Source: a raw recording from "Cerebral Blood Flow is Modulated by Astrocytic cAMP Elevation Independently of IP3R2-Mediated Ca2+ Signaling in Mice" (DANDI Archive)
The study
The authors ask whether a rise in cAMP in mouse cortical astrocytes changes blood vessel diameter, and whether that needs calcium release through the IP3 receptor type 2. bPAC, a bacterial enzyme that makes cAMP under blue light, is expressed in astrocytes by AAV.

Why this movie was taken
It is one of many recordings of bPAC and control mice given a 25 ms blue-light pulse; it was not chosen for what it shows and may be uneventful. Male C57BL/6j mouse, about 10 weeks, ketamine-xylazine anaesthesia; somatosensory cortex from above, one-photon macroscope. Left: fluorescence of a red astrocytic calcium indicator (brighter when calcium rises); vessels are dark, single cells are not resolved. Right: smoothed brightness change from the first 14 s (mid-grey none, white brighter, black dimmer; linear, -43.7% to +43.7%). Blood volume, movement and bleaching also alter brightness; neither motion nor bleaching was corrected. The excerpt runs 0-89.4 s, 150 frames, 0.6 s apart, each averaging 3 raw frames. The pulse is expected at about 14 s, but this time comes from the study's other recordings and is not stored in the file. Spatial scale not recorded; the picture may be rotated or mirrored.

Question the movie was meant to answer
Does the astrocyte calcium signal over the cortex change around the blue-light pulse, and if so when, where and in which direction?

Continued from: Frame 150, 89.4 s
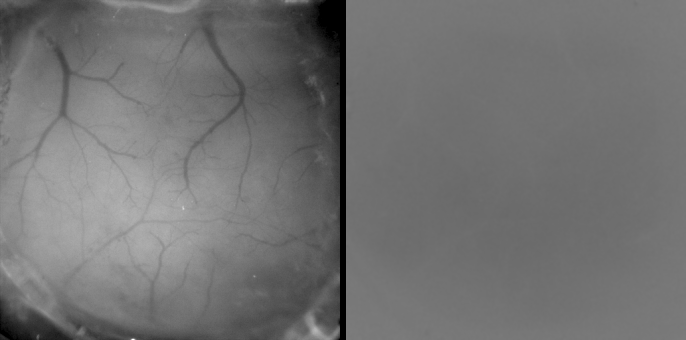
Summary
Astrocytes tile the cortex and contact its vessels. Blue light should make bPAC produce cAMP inside them, and the red indicator reports whether calcium follows. Under ketamine-xylazine the population was quiet through 15.6 s. Calcium then rose almost together over a broad central area, first visible at 16.2 s, and climbed about 9-10 points per 0.6 s to nearly 40% above baseline by 18.6 s. It passed the map's limit by 19.8 s and peaked near 21 s centrally and about 22 s at the margins. Store release outpacing SERCA and membrane pumps, then shutting off, would explain this, but neither cAMP nor release was measured. The central signal fell to just under 20% at 26.4 s and had mostly recovered by about 32 s, without a travelling front. The cortex then dimmed, to about 8% below baseline centrally at about 43 s, and recovered only partly, to about 7%, by 89.4 s. Large pial vessels showed no clear calibre change, their trunks staying within about 2% of their starting width, and no second calcium rise appeared.

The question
Yes, the signal changes. It rises across most of the cortex, strongest centrally and weaker at the margins and in the wedge between the vessel trees. The rise appears at 16.2 s, grows through 16.8-20.4 s, peaks near 21-22 s and decays through 24.0-31.8 s. A dimming follows, clear at 34.8 s and still present at 89.4 s. The movie answers when, where and in which direction clearly for the rise, although clipping hides its true peak. For the cause, two control mice of the same study given the same pulse show only a slow dimming of about 2-3%, and three further bPAC recordings, one from this mouse, show a similar rise and dimming. That supports bPAC over a direct light effect. The pulse time is still inferred, and IP3 receptor type 2 is not tested here. The answer is partial for the dimming, which may not be calcium.

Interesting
First, the dimming outlasts the calcium rise several-fold and is deepest where the rise was largest. The late decay runs into it smoothly, and from the mid-40s the gap between centre and margins shrinks by about a third, whereas in the controls it widens. It could mean calcium below rest or added capillary blood, with some bleaching on top. I am confident that it occurs and is partly reversible, not of its cause. A calcium-insensitive reference fluorophore with haemoglobin reflectance imaging, and a no-pulse recording, would separate these.

Second, the astrocytes that lead the rise are not the last to recover: the central patch dominates at 18.6 s, but a territory beside it is the most raised from 24.0 to 31.8 s, although it peaked lower and its resting glow is weaker. Its decay is slower, with a time constant of about 4.6 s against 3.9 s centrally. Regional differences in release or clearance are possible, as is a locally later undershoot. I am fairly sure of the pattern. Repeated pulses, two-photon imaging and expression maps would test it.

Third, a faint separate band near the far edge rises and falls with the main response (18.6-26.4 s), about a point above the tissue next to it. It may mark patchy bPAC expression, uneven light or more responsive cells. I am fairly sure it is there, unsure why. Histology and moving the light spot would help.

